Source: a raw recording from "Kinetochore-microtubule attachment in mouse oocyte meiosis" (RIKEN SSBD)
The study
The authors ask how the stability of kinetochore-microtubule attachments is regulated in space and time during meiosis I in mouse oocytes, including the role of Aurora B and C kinases.

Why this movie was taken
It is one of a set following Aurora B/C activity on chromatin, probably to test how the sensor responds to the Aurora inhibitor AZD1152. The oocyte expresses an H2B-tagged FRET sensor. The archive says 500 nM AZD1152 was added 1.5 h after nuclear envelope breakdown, but the frame of addition and the stage at the first frame are not recorded, and this oocyte may be an untreated control. Left: confocal fluorescence, maximum projection of 5 planes 5 µm apart; green is the donor channel, magenta the acceptor, scaled separately, so hue is not a calibrated ratio. Right: transmitted light, middle plane. 47 frames, about 5.03 min apart, 0 to 231.3 min; field 30 µm, 0.119 µm per pixel. Images are smoothed with fixed contrast; bleaching is uncorrected. Whole-field jumps are probably microscope re-centring. Nobody chose this recording for what it shows.

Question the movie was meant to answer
Does the signal of the chromatin-targeted Aurora B/C sensor change over time in this oocyte, and how do the chromosomes' arrangement and position change?

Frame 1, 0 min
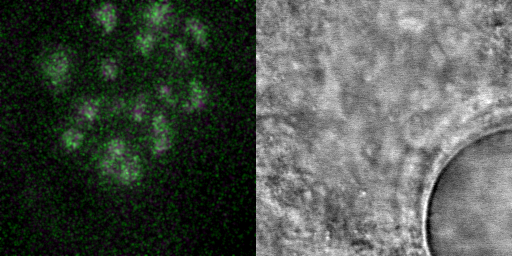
The oocyte is in meiosis I, when the 20 mouse bivalents (paired homologues held together by crossovers) must attach to a spindle that assembles without centrosomes. Aurora B and C, in the chromosomal passenger complex, phosphorylate kinetochore proteins and so weaken microtubule attachments, letting wrong ones be released. Phosphatases oppose them, and attachments normally become stable only gradually. Here the H2B tag holds the sensor on chromatin, where it reports the local balance between kinase and phosphatase. In chromatin-targeted Aurora B sensors of this design, phosphorylation lowers FRET (PMC4798973), so donor rises relative to acceptor; inhibition by AZD1152 should do the reverse. The sensor does not read attachment directly.

At this moment the chromosomes are condensed but not aligned: roughly 17 separate sensor-positive bodies, close to the expected 20 bivalents once overlap is allowed for, are scattered over at least 22 µm with no plate, and the set runs out of the field on one side. The surrounding cytoplasm is smoother than the granular cytoplasm beyond it, and no nuclear envelope or nucleolus is evident, which fits early prometaphase after envelope breakdown, though the exact stage is a guess. Donor outweighs acceptor on the chromosomes at this display scaling, which serves as the baseline. The large smooth sphere nearby is probably an oil droplet left by microinjection.

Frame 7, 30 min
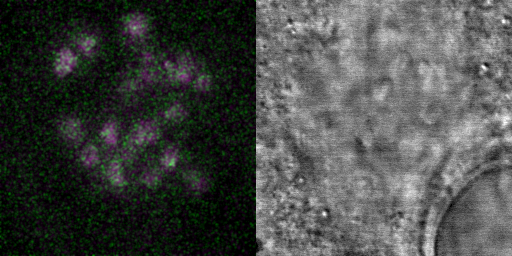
Aurora B/C is probably losing ground to phosphatase across all the chromatin. The donor-to-acceptor ratio on the chromosomes starts to fall at about 10 min, passes its steepest drop between 10 and 20 min, and by 30 min is little more than half its starting value. The two channels move in opposite directions, donor down by roughly a quarter to a third and acceptor up by about a quarter, as expected if FRET rises because the sensor is dephosphorylated. Bleaching alone would not raise the acceptor. Acceptor maturation could, but it should act in every oocyte, and of three others recorded in this session two show the same early fall while one, whose chromosomes were already gathered, shows none. AZD1152 reaching the oocyte around the first recordings would explain this best, although its addition is not recorded and a natural decline is not excluded.

The bivalents are being moved about but not yet congressed. Individual bodies shift by a micrometre or more between recordings and change neighbours, most noticeably in the interior, yet at 30 min the set still spans about 20-23 µm with no plate or clear axis. Microtubules growing from many acentrosomal organizing centres, together with motors on chromosome arms and kinetochores, probably drive these short-range moves; the spindle itself is unlabelled. The organelle-poor zone around the chromosomes persists, consistent with prometaphase.

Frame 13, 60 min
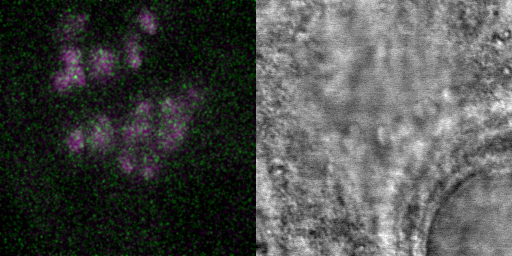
The bivalents are being sorted from a scattered cloud into larger groups, but they have not congressed to a plate. Until about 45 min they keep shuffling, with several still in the interior. At 50 min a chromosome-poor channel crosses the set, is less clear at 55 min, and at 60 min is a few micrometres wide, with a smaller group on one side and a larger one on the other.

This is unlikely to be anaphase, because no metaphase plate came first and the groups are unequal and loose. In other mouse oocytes, bivalents move along the surface of the growing spindle toward its equator and form a prometaphase belt (PMC12457643). The channel may be such a microtubule mass seen in projection, though the spindle is unlabelled and bodies that seem to merge may only overlap.

The sensor completes its fall by about 35-40 min and then levels off, with the donor-to-acceptor ratio at a little under half its starting value. The balance on chromatin has therefore probably settled in a new, low-phosphorylation state. A smooth fall lasting about half an hour followed by a plateau is what an inhibitor entering the oocyte could produce, so the lack of a one-frame step does not argue against AZD1152, but the moment of addition cannot be read from it.

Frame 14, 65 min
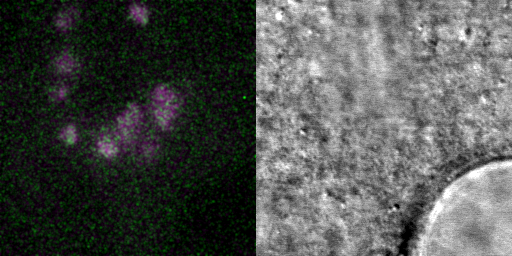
The bivalents now appear as an open arc around a chromosome-poor interior about 9 µm across, instead of two groups separated by a channel, and they still form no plate. This fits chromosomes lying on the surface of a growing microtubule mass, although the spindle is unlabelled. The change cannot be read as movement alone: the droplet edge and granules are suddenly in different focus, so the widely spaced planes probably now sample another depth. The interior bodies and much of the compact cluster seen at 60 min are no longer visible, and those bivalents may simply lie between or outside the planes. The two groups at 60 min may therefore have been partly a projection effect.

The sensor remains mostly acceptor-weighted. A few bodies look relatively richer in donor, but within the noise and the depth change this does not establish a local return of Aurora B/C activity, and there is no uniform step that would mark inhibition.

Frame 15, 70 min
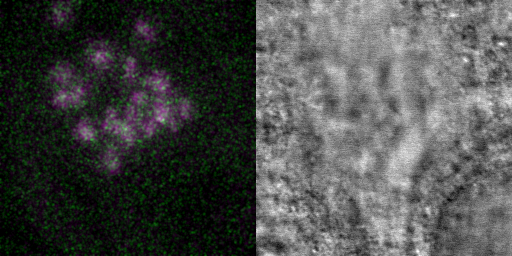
The bivalents are still in prometaphase. About a dozen bodies or clusters are visible again, spread over roughly 17-19 µm, with the densest group on the droplet-facing side and looser ones opposite. Most of this reappearance is not movement: the droplet edge has lost its sharp focus and the smooth, organelle-poor zone around the chromosomes is clear again, so the planes have shifted depth once more. The open arc at 65 min was therefore largely a sampling effect and should not count as evidence for a chromosome belt.

A chromosome-poor pocket of about 4 µm remains between the groups. Its persistence here keeps a central microtubule mass with bivalents around it plausible, but the spindle is unlabelled and there is still no plate.

The sensor stays acceptor-weighted and fairly even across the chromosomes. The possible donor-richer bodies at 65 min do not develop into a trend, so there is no sign that Aurora B/C activity recovered or fell abruptly.

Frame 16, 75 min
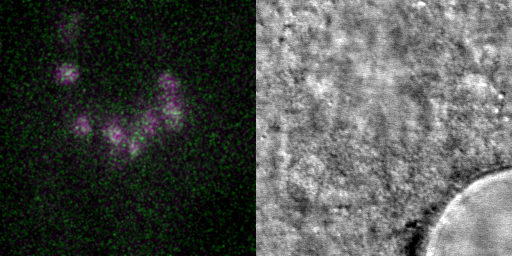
The bivalents are probably still held around a prometaphase microtubule mass, and little real movement can be shown over these five minutes. The visible bodies fall from about a dozen to seven or eight, in an arc around an empty interior roughly 10 µm across. However, the droplet edge has snapped back into sharp focus, as at 65 min, so the missing bivalents most likely lie between or outside the planes. Several of those that remain, on the droplet-facing side and the far flank, sit within about 1-2 µm of bodies seen at 70 min.

The same arc at two visits to a similar depth means I dismissed it too fully at 70 min: in this part of the set the bivalents do seem peripheral, with the others at another depth. That suits a shell or belt around an unlabelled spindle, but proves neither. There is still no plate.

The sensor stays acceptor-weighted within the noise, giving no sign of an abrupt change in Aurora B/C activity.

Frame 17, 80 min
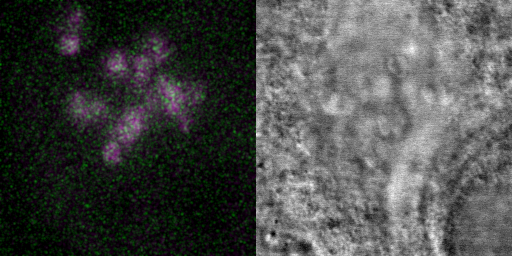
The bivalents are still in prometaphase, and the interior that looked empty at 75 min holds chromosomes at another depth. About nine or ten bodies or clusters now span roughly 17-18 µm, and three of them lie where the arc's opening was. They are unlikely to have moved in within five minutes: the droplet edge has blurred and the smooth, organelle-poor zone is clear again, as at 70 min, so the planes have probably returned to that depth.

This refines my 75 min reading. A belt seen end-on should stay hollow at every depth, so these bodies weaken that version, whereas a shell would have chromosomes over its near or far face. A disordered cloud fits too, and the spindle is unlabelled. Only a pocket of about 3-4 µm remains between the groups, and there is no plate.

The sensor stays acceptor-weighted on all the bodies, with no step beyond the noise, so no abrupt change in the Aurora B/C-phosphatase balance is visible.

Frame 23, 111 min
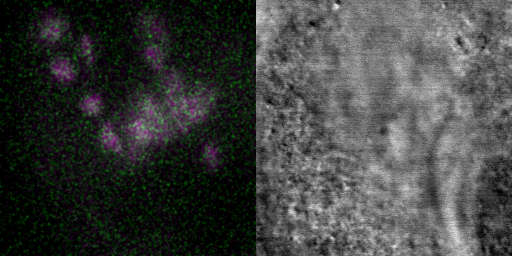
The bivalents first draw together and then loosen again, so congression is still not holding. By 91-96 min most form one group about 12 µm across with only a few stragglers, but from 101 min separate bodies reappear. At 111 min a dense, oblong group about 10 µm long is flanked by a loose row of five bodies, two more beyond its far end and one near the droplet. The whole set spans about 24 µm. The row recurs from 101 to 111 min, so it is not a one-frame depth artefact, although focus drifts and some bivalents may simply have entered the planes.

The dense group could be a partial plate, or just overlap in projection. Stragglers probably lack stable bipolar attachment, or are being moved by an unlabelled spindle that is still reorganizing.

The sensor stays acceptor-weighted on isolated bodies. The dense group looks slightly donor-richer at 111 min, but overlap and noise could explain this, so neither a fall nor a recovery of Aurora B/C activity is established.

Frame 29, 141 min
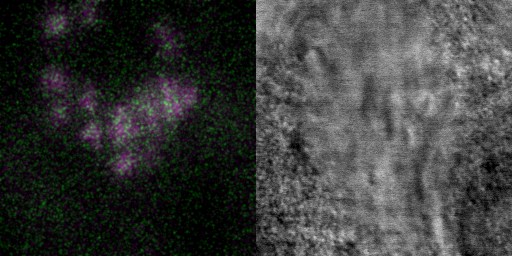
The bivalents are now split between a lasting dense group and a set of stragglers that fail to join it. The group keeps its tilt for 30 min despite focus drift and narrows from a broad patch to a bar about 10-11 µm long and 4-5 µm wide, clearest from 131 min. This favours a partial plate over the chance overlap I allowed at 111 min. It also lies obliquely across the smooth, organelle-poor zone, as a plate crossing a spindle might, though the spindle is unlabelled.

About seven or eight bodies remain outside it, mostly to one side. They shift by a few micrometres and regroup without net congression, so they probably lack stable bipolar attachment. The droplet-side body nears the group by 126 min, but its later path is ambiguous. Aurora inhibition can leave chromosomes misaligned in oocytes, but slow prometaphase in an untreated one could look the same.

The sensor stays acceptor-weighted overall; donor speckle in the group fluctuates without a trend, so no change in Aurora B/C activity is established.

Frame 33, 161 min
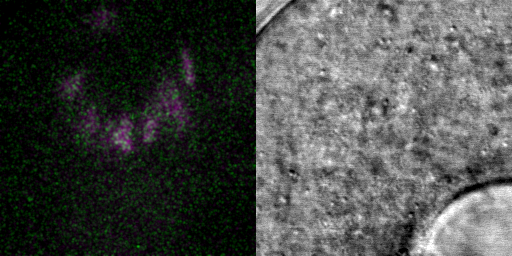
The bivalents are opening from the oblique bar into a curved arrangement, so congression still fails to settle. By 146 min the bar has separated into two lobes. By 151-156 min these lobes and the nearest stragglers form one crescent, and at 161 min it is a U about 14 µm across, with one faint body near its open side. The crescent appears before the abrupt refocus at 161 min, so it is probably real rearrangement, though that depth change could explain the thinner, dimmer bodies.

This weakens my partial-plate reading at 141 min: the bar may have been part of a curved belt, or a plate that did not hold. The interior stays empty through the refocus, which revives a belt around the unlabelled spindle, but does not prove it. A narrow body about 4 µm long at one tip could be a bivalent stretched by opposing pulls, or one seen lengthwise.

The sensor stays acceptor-weighted. The 161 min dimming affects both channels, so it shows no change in Aurora B/C activity.

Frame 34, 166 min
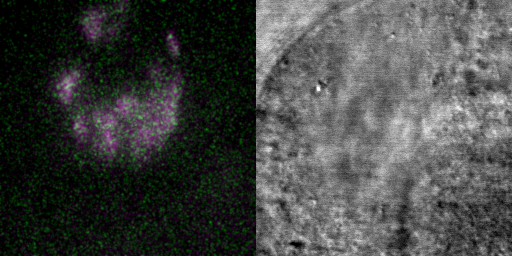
The bivalents remain in prometaphase. The fuller set now visible is a broad mass about 12 µm across and up to 8 µm deep, with three or four bodies outside it. Most of this gain is probably not movement: the droplet has vanished from focus, the smooth, organelle-poor zone is clear again and the oocyte edge looks closer, all consistent with another depth change. The apparent approach to the cortex is therefore not evidence of spindle migration.

Chromosomes now occupy the deeper part of the U, so its emptiness at 161 min was partly a sampling effect and I leaned on it too much as support for a belt. An empty pocket about 6-8 µm across persists toward the open side, so a curved sheet or partial shell around the unlabelled spindle remains possible. The narrow body at the U's tip now appears detached, perhaps an unstably attached bivalent, though its identity across the refocus is uncertain.

The sensor brightens in both channels and stays acceptor-weighted, showing no change in Aurora B/C activity.

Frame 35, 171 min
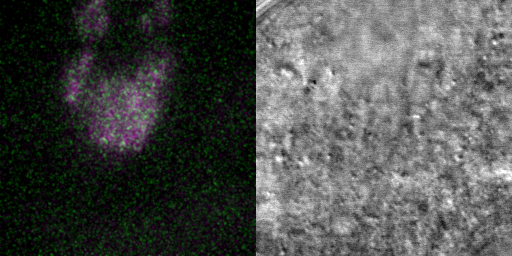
The bivalents are still in prometaphase and show no clear progress towards a plate. Most of the set now overlaps in a dense, rounded mass about 9-10 µm across, with one arm on each flank reaching around a pocket that has narrowed to about 5-6 µm. At least two bodies or clusters lie beyond the open side, cut off by the field edge, so the full set cannot be counted.

Some compaction is possible, but the focus has changed again: granules now cross much of the area that looked smooth, and the oocyte edge has receded by several micrometres while the chromosome mass shifted only about 1 µm. That mismatch supports treating the apparent cortical approach at 166 min as a depth effect. The surviving pocket still allows a cup-shaped sheet or partial shell around the unlabelled spindle. The narrow body has no certain counterpart, so its detachment cannot be followed.

The sensor remains acceptor-weighted on the outlying bodies. Donor speckle in the mass coincides with overlap and does not establish renewed Aurora B/C activity.

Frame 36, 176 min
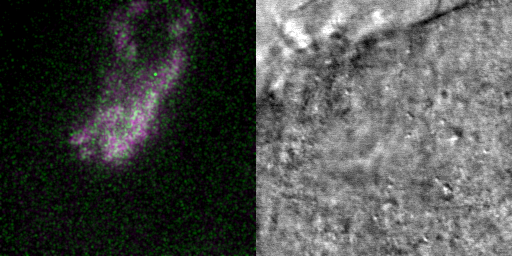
The bivalents change from a rounded mass into streaks drawn out along one axis, so they may be leaving prometaphase without having aligned. Within five minutes the mass of 171 min projects as an oblique band roughly 19 µm long, with a dense end 7-8 µm wide and a thinner arm that runs past a pocket about 4-5 µm across. A separate cluster flanks the pocket's other side. There are not two matched sets, so this is not a clean anaphase. However, elongated chromatin with no preceding plate could also come from an anaphase-like spindle pulling on bivalents that cannot separate properly.

The surface changes too. A dark, edge-like boundary has entered view with irregular, cytoplasm-like material beyond it, and some chromatin projects across that boundary. In other mouse oocytes, loss of both Aurora B and C activity displaces the checkpoint protein BUB1 from kinetochores, and the oocytes start to extrude a polar body (PMC3937256), so an attempt at division is plausible. The cytoplasmic granules no longer match those at 171 min, though, and a new position, depth or tilt could account for part of the band and for the overlap with the boundary.

The sensor stays acceptor-weighted along the arms. The paler dense end has more signal in both channels, so it establishes no change in Aurora B/C activity.

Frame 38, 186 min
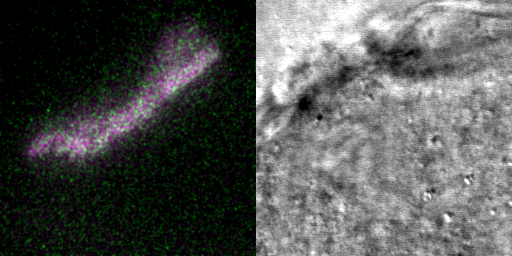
The bivalents are now drawn out into one continuous, gently curved band, probably by an elongating spindle or one seen from a new angle. The band of 176 min, about 19 µm long, reaches roughly 23 µm at 181 min and 25 µm at 186 min, is mostly 4-5 µm thick, and turns by about 20-30°. The pocket and flanking cluster have closed into a faint fan at the far end, and single bodies are no longer resolved. Chromatin already tends to collect toward both ends, leaving a somewhat weaker middle.

This could be an anaphase-like effort in which unaligned bivalents are pulled lengthwise but stay connected, since no compact plate came first and nothing separates into two sets. A sheet of chromosomes tilting edge-on could give a similar outline, and the cytoplasmic granules still do not match between recordings. The band runs roughly along the dark boundary and at one end projects across it, into the irregular material outside. If that material is a protrusion of the oocyte, the chromatin may reach into it, but a difference in depth is not excluded.

The sensor stays acceptor-weighted. Extra donor speckle follows the dense core, so no change in Aurora B/C activity is shown.

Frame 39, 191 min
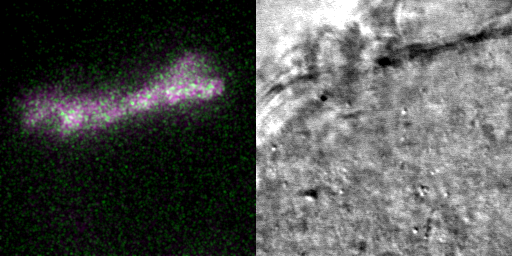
The bivalents keep the linked, drawn-out arrangement seen at 186 min, but its axis has turned and its middle is thinning. The band is still about 24 µm long, and its ends have moved 4-5 µm in opposite directions, a further rotation of roughly 20° in the same sense as before. The fan at one end remains attached, so the chromosomes probably move together, perhaps held by one unlabelled spindle. The whole oocyte may have rolled instead, because the edge and granules have also changed.

Chromatin is now clearly denser toward the two ends, about 15 µm apart, while the signal midway has dropped to about half of theirs. That is the direction expected if opposing pulls drew bivalents apart, but the ends have not moved farther from each other and the bridge is unbroken, so neither a plate nor a completed separation is present. One end now projects about 6 µm inside the visible oocyte edge while the other still overlaps it.

The sensor stays acceptor-weighted. Donor speckle is sharper in the dense patches, but its graininess and the chromosome overlap prevent reading it as recovered Aurora B/C activity.

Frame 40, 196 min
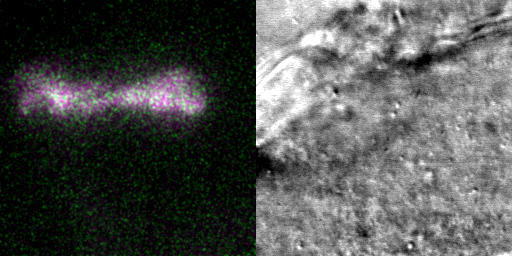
The bivalents look like a failed or unfinished separation: two dense ends joined by a thin chromatin bridge. The band turns by another 10-15° in the same sense and measures about 22 µm. Both ends fan out to 5-6 µm, one of them faintly forked, around a middle about 3 µm deep with less than half the signal of the ends. The dense ends lie about 13 µm apart, slightly closer than at 191 min, so they are no longer being drawn apart even though the middle is at its thinnest.

Bivalents pulled toward the poles of an unlabelled spindle but unable to part would look like this, and so would a curved sheet seen nearly edge-on. One end now projects into a bright, rounded bulge of the oocyte surface. In other mouse oocytes the membrane beside the spindle begins to protrude only once anaphase has started (PMC6168559), so the bulge favours a meiotic exit with chromatin trapped between oocyte and protrusion. A change of depth could still have brought the bulge into view.

The sensor stays acceptor-weighted; donor speckle is more evenly spread, without a step that would signal changed Aurora B/C activity.

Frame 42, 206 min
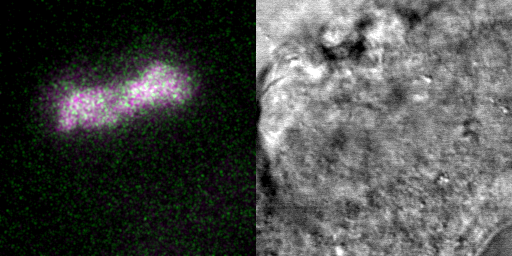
The bivalents are drawing back together along the band instead of separating, and the band reverses its turn. It shortens from about 22 µm to 20-21 µm at 201 min and 17 µm at 206 min. Its two dense ends come from roughly 13 to 11 and then 8 µm apart, while the thin middle thickens to 4-5 µm. The axis, which had been turning one way since 176 min, now swings about 15° the other way.

This is the opposite of poleward movement in anaphase. If the bivalents had been pulled toward two poles without parting, the pull may now be relaxing so that the linked chromatin collapses inward. Foreshortening of a tilted sheet could explain some of the shortening, because the edge and granules also change. Renewed congression to a plate is another possibility, but a waist and a slight bend still separate the ends. The oocyte surface beside the band remains bulged and irregular, consistent with an attempted protrusion.

Donor looks stronger where the chromosomes are densest, but acceptor brightens there too. The sensor shows no step that would establish changed Aurora B/C activity.

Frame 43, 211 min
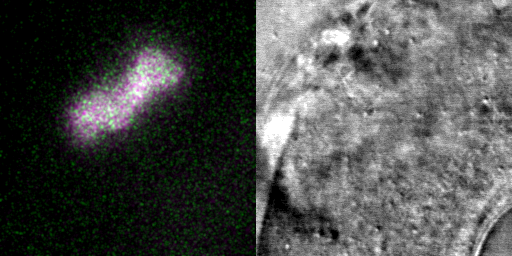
The bivalents keep collapsing inward as one linked set. The band shortens again, from about 17 to 15 µm, and the bridge between its two denser ends nearly fills in, so chromatin now runs almost evenly along it. The ends themselves still converge, from about 8 to 6 µm apart, continuing the trend of the previous interval, and nothing suggests a late separation. Linked chromatin relaxing after a failed pull would behave this way; gathering toward a plate is possible, but widths of 5-6 µm at the ends and a residual bend make it a poor plate.

The axis also turns by roughly 20° in the same sense as since 196 min, while the oocyte edge changes shape and a curved boundary, probably the droplet, enlarges at the far side. Foreshortening of a tilted sheet therefore remains an alternative for part of the shortening. The chromosome-side surface still carries irregular bulges.

The sensor keeps acceptor-rich margins and donor speckle in the dense core, with no step that would show a change in Aurora B/C activity.

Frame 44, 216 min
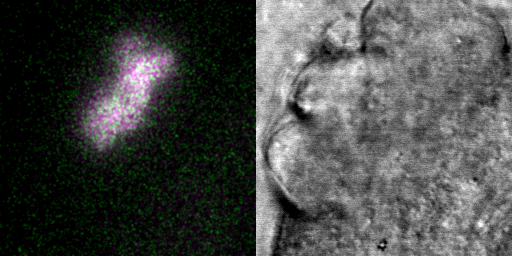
The oocyte surface beside the chromosomes is now clearly protruding. Its cortex shows two rounded bulges separated by a sharp notch, with fairly smooth cytoplasm inside, and the chromatin band lies roughly 4-6 µm inside this edge, one half facing each bulge. In other mouse oocytes the membrane next to the spindle protrudes after anaphase onset, driven by actin, and it does so even when chromosomes fail to segregate and become trapped in the furrow (PMC6168559). The bulges and notch therefore probably belong to an attempted, abnormal polar body extrusion, though a surface fold or a new depth revealing an older shape is possible because the droplet is gone and the granules have changed.

The bivalents themselves stay one linked set. The band turns another 20-25° and is about 15 µm long, its denser ends no closer than at 211 min, so the inward collapse has paused. Its waist thickens to about 5-6 µm while one end forks. Chromatin crosses the level of the notch unbroken, so no chromosomes have been partitioned into a polar body.

The sensor brightens in both channels in the dense core, with no step indicating changed Aurora B/C activity.

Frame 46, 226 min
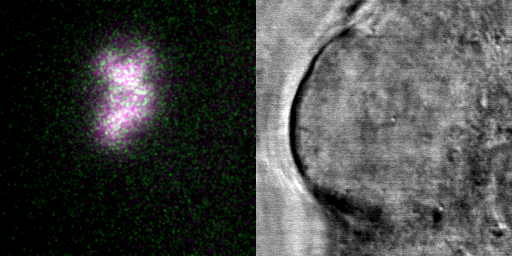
The protrusion is broadening and losing its inward folds, so an attempted polar body is probably being taken back. The notch of 216 min is gone by 221 min, when one rounded bulge remains with a pinched shoulder at its base, and by 226 min it is a single smooth cap about 19 µm across, poor in organelles, with chromatin some 7-8 µm inside its edge. Oocytes that lack both Aurora B and C activity, or are treated with Aurora inhibitors, can begin a polar body, fail cytokinesis and retract it (PMC3937256); this surface behaves in that way. A different depth could still explain part of the change, since the cytoplasm also differs.

The bivalents stay one linked set. The band shortens slightly, from about 15 to 13 µm, while turning another 20-25°. Its forked end spreads to about 7 µm, leaving a stubby, uneven mass and no flat plate. Chromatin remains continuous between the ends, so none has been segregated, and foreshortening may exaggerate the compaction.

The sensor keeps acceptor-weighted margins around a core bright in both channels, giving no evidence of altered Aurora B/C activity.

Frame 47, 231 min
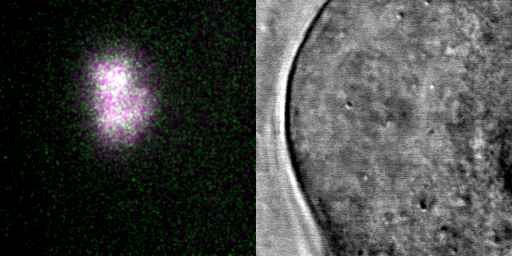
The oocyte ends the recording with its chromatin in one compact mass and no polar body in view. The cap has lost the shoulders that bounded it, and the cortex now curves smoothly out of the field with chromatin still about 7 µm inside it. Following the bulges of 216 and 226 min, this fits retraction of a failed protrusion, although the granules changed too and another depth would show a different profile.

The fork of 226 min has closed into a dense, rounded end and the other end has broadened, leaving a two-lobed mass about 11-12 µm long and 7 µm wide with a shallow dent on one flank, turned another 15-20°. It is too thick and uneven for a clear plate. Bivalents that were pulled on but never parted could finish as such a clump; a sheet turning toward face-on could look similar. The surrounding cytoplasm stays organelle-poor.

The sensor brightens in both channels at the dense end, without a step. Over the movie the one large change is the early rise in FRET, complete within about 35-40 min and never substantially reversed, so low Aurora B/C activity probably preceded and accompanied these hours of misalignment and the failed division. That course suggests AZD1152 treatment, but nothing recorded here proves it.

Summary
In meiosis I, mouse bivalents attach to a spindle built without centrosomes. Aurora B/C destabilises wrong attachments and phosphatases oppose it; the H2B-linked sensor reports their balance on chromatin, not attachment itself. At 0 min, roughly 17 condensed bodies lay scattered over at least 22 µm in organelle-poor cytoplasm. The sensor then shifted toward acceptor within about 35-40 min. The bivalents shuffled for nearly three hours without a stable plate, with depth changes making some appear and vanish (65-80 min); a dense oblique group at 111-141 min opened into a crescent or U by 151-161 min. From 176 min chromatin was drawn into a linked band, about 25 µm long at 186 min and thinnest in its middle at 196 min, then collapsed to a mass of 11-12 by 7 µm at 231 min. Meanwhile the nearby oocyte surface bulged and smoothed again. This probably was an anaphase-like exit with failed segregation and a retracted polar body. No metaphase plate, clean separation or finished polar body was seen.

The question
Largely answered. The donor-to-acceptor ratio begins to fall near 10 min, is half-way down near 20 min, and levels off by 35-40 min at a little under half its start. Donor falls while acceptor rises, so FRET probably increases and the sensor is dephosphorylated; bleaching alone would not do this. Two of three other oocytes from this session show the same early fall; the third, already gathered at its first frame, stays flat, which argues against a general effect of acceptor maturation. AZD1152 acting from about the first frames is the likeliest cause, but no record proves treatment. The ratio later creeps up by about a tenth as chromatin packs together, too little to show kinase recovery. Arrangement runs from scattered bodies (0 min) to a curved set (166 min), a drawn-out band (186 min) and a compact mass (231 min). Chromatin is near the cortex late, but re-centring and depth changes prevent measuring migration.

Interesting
1. Unaligned bivalents are pulled into a 25 µm band that thins in the middle (186-196 min), then falls back together; its dense ends close from about 15 to 6 µm between 191 and 211 min. The two oocytes with the same sensor fall also stretch unaligned chromatin late in their recordings, and one then has it parted beside a surface cleft. If the first frame lies near 1.5 h after envelope breakdown, this is early compared with the usual 7-9 h for anaphase and polar body extrusion (PMC6168559), as expected if the checkpoint is weakened. Confidence is moderate; tilt may explain some of the shortening. Labelled microtubules, a securin or cyclin B reporter and full z-stacks would test it.

2. The oocyte surface shows two bulges at 216 min, a broad cap at 226 min and a smooth edge at 231 min. Loss of Aurora B and C activity makes oocytes start, then retract, a polar body (PMC3937256). Confidence is moderate, because depth also changed. Three-dimensional membrane and actin imaging would tell.

3. The band turns as one linked set, roughly 50° one way from 176 to 196 min and then about 100° back by 231 min. The spindle could rotate, or the whole oocyte could roll as its surface deforms. I am fairly sure of the turning, unsure of its cause. Labelled spindle poles and cortical landmarks would separate these.

